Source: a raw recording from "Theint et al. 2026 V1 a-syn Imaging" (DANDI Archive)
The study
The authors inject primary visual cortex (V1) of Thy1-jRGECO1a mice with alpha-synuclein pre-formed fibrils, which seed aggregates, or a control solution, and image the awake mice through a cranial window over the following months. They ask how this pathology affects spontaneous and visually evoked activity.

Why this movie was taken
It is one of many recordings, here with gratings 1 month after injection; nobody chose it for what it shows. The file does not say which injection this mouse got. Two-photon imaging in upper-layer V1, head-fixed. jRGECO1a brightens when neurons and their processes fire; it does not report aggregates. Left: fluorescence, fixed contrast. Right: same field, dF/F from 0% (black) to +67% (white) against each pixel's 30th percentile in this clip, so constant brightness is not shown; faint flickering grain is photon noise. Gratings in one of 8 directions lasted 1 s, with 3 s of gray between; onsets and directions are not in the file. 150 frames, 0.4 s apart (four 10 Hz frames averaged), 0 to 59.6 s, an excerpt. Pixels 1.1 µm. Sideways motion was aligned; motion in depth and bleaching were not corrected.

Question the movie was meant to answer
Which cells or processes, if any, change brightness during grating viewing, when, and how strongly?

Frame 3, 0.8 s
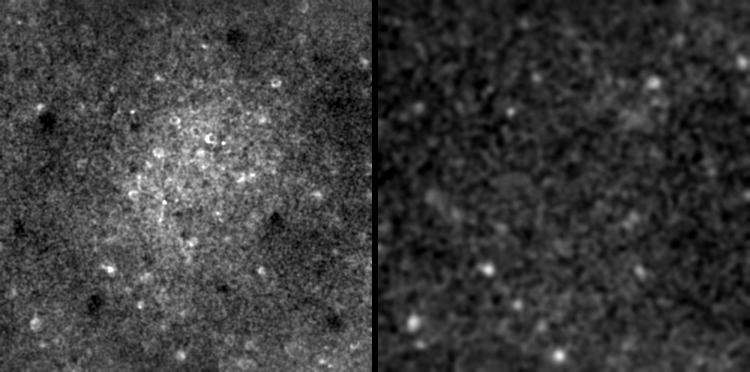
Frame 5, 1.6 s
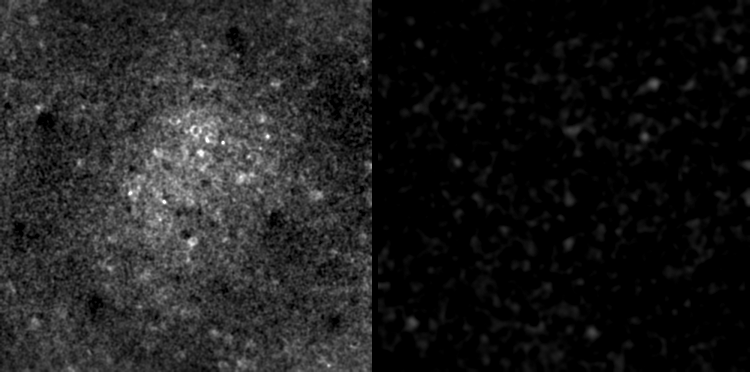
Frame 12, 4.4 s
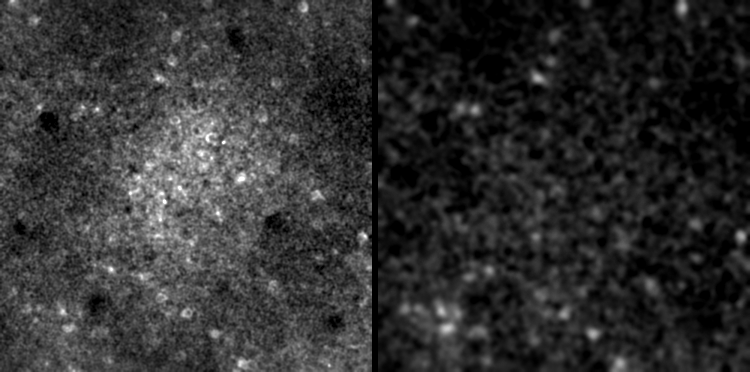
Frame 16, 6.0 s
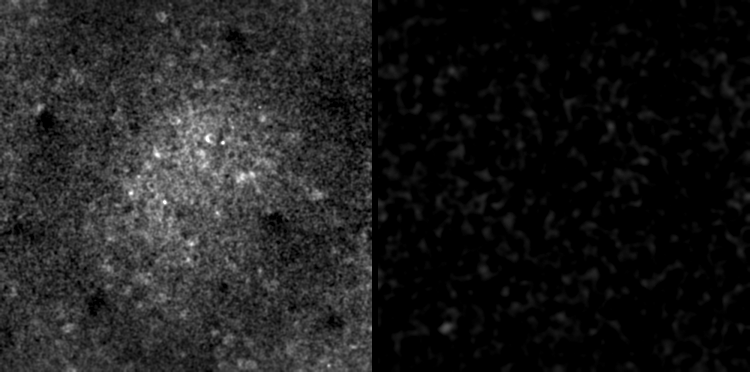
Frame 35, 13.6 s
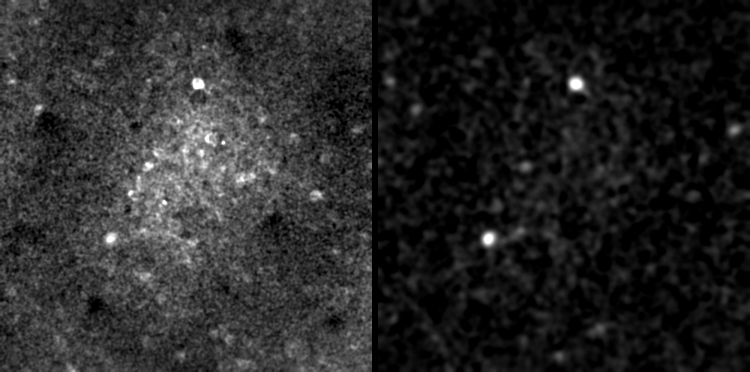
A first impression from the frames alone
Different neurons appear to occupy different slots of a 16 s sequence, as four orientation channels would. The lower-left vessel cell peaks near 4.8, 20.8, 36.8 and 52.8 s. One lower-edge cell is bright at 0.8, 16.8 and 49.2 s, another at 8.4, about 24, 40.0 and 56.0 s, and the upper-edge cell at 11.6, 27.2 and about 44 s. Together these cover all four 4 s slots. Mouse V1 has intermixed orientation-tuned neurons, and a fixed order of eight equally spaced directions would return to the same orientation every 16 s. Matching is not perfect: both lower-edge cells also fire at other times, one expected event near 32.8 s is not established, and the upper-edge cell fires at 6.8 s. The extension from one cell to four slots is therefore a hypothesis.

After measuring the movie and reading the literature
Visual neurons follow a repeating grating order
While a mouse watched striped patterns, different brain cells lit up at different steps of a sequence that came round every 32 seconds, with a weaker echo at 16 seconds, as ordinary direction-tuned visual neurons would do; only one of the four cells first named shows it clearly by itself.

The stimulus log needed to name directions is missing, and only one of the four named cells passes alone. The claim kept is narrower than the first reader's: a repeating 32 s order with a weaker 16 s echo.

Mouse visual cortex neurons often prefer one grating direction or orientation. If eight directions come in a fixed order, each neuron brightens when its direction comes round. The first reader proposed a 16 s cycle of four orientation slots from four cells.

All four are real somata. The cell beside the lower-left vessel peaked at 5.2, 21.2, 36.8 and 53.2 s and beat shuffled 4 s blocks (p=0.009). One lower cell was silent at 32.8 s and fired between slots (p=0.054); the other had its four listed events and equally large ones elsewhere (p=0.10); the upper cell drifted in phase (p=0.14). Together the four do pass (p=0.001-0.002), and three without the vessel cell pass weakly, but they were picked for looking periodic.

The population is clearer. Patterns 32 s apart resembled each other in this movie and the three other grating movies, from three mice, after correction for choosing the sampling phase (p=0.0002 in 4 of 4), and in neither spontaneous movie (0 of 2). In this movie 7 of 7 pairs agreed, and 24 of 118 cells repeated an eight-step profile, against about three by shuffling. A reshuffled order is therefore very unlikely within these clips, which hold fewer than two full cycles.

The 16 s echo is small. Held-out response was 0.64 at the preferred step, 0.07 four steps away and about -0.2 two steps away. The opposite step ranked second in 27 of 82 reliable cells, where 12 are expected, and 7 of 24 here. Yet in each movie taken singly, its excess over neighbouring steps has an interval including zero. It is the expected mark of direction-selective cells answering weakly to the opposite direction, but that identity is inference. Steps three away tended to exceed steps one away, reliably in 1 of 4 movies; a 135-degree order or suppression by the preceding grating could do this.

Averaging, surround subtraction and excerpting did not produce the effect: it survives other regions and no subtraction, there are no repeated frames, and identical processing leaves spontaneous clips flat.

The nearest opened paper, PMC6181368, already shows direction preference in Thy1-jRGECO1a V1 neurons; PMC6448874 shows two-peaked tuning and PMC4974656 diverse preferences. The source preprint could not be read, and the injection is unknown, so nothing here bears on alpha-synuclein. What remains is practical: the stimulus cycle can be read from unlabelled activity.

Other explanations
(1) Post hoc choice of active cells. For: 3 of 4 fail or are marginal alone and the upper cell drifts in phase. Against: the four pass jointly, though selected. Likely for the upper cell; about 1% for the population effect.
(2) Directions reshuffled each cycle. Test: phase-corrected 32 s similarity, p=0.0002 in 4 of 4 grating movies. About 2%.
(3) Direction selectivity alone, the 16 s peak being a by-product. For: single-movie CIs include zero; the 16 s fold counts 32 s cells; low similarity at +/-1 and +/-2 could lift +4 in the permutation test. Against: 27 of 82. About 15%.
(4) Arousal, running, focus or brightness shared by the field. Field brightness fluctuates with a 4 s comb in places, but shared changes cannot give different cells different steps, and the 32 s return survives removing the cell mean. Under 2%.
(5) Internal sequences. Absent without gratings in 2 of 2 movies; one control is the same mouse five months later, the other a different mouse. Under 1%.
(6) Altered tuning from alpha-synuclein. Cannot be tested: the injection is not in the file.

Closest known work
PMC6181368 (opened), nearest: Thy1-jRGECO1a mice, two-photon V1, eight drifting directions, single neurons with a preferred direction and an orientation index. Same indicator, area and stimulus class; differs in having known directions and no fibrils.
PMC6448874 (opened): eight directions at 45 degrees, two-peaked tuning, 133 of 488 neurons orientation-tuned under two-photon; its order was pseudo-random, so no fixed 32 s return is expected.
PMC4974656 (opened in passages): V1 tuning is diverse, with weak local clustering; no sequence.
PMC8643497 (abstract only): cortical circuit dysfunction with alpha-synuclein pathology; does not address this.
Left as new: no biology; only that the stimulus cycle can be read from these unlabelled clips.

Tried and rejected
Four-slot coverage as evidence: random preferred steps also cover all slots. Phase set by mean activity: the lag-8 step similarity was then weak in mouse 458 (0.024, p=0.046); its best phase gave 0.49, p=0.0002 corrected. Reliable-cell count is weak in the second movie of mouse 284 (9 of 109; shuffled max 7), where autocorrelation at 28 s (0.118) nearly equals 32 s (0.130). In mouse 307, 32 s (0.096) barely exceeds 4 s (0.094). Common stimulus clock across recordings: best phases differ. Cyclic alignment of step structure between movies: no unique match.
Processing: duplicated or spliced frames not found (highest frame correlation 0.56 in the main movie, between adjacent frames). The result survives no surround subtraction and ROI radii 3 and 7 px (32 s similarity 0.35-0.38). Averaging four frames limits timing to 0.4 s but cannot create a 32 s return of cell identity; the same processing gave none in spontaneous clips. The 60 s excerpt holds fewer than two full cycles.

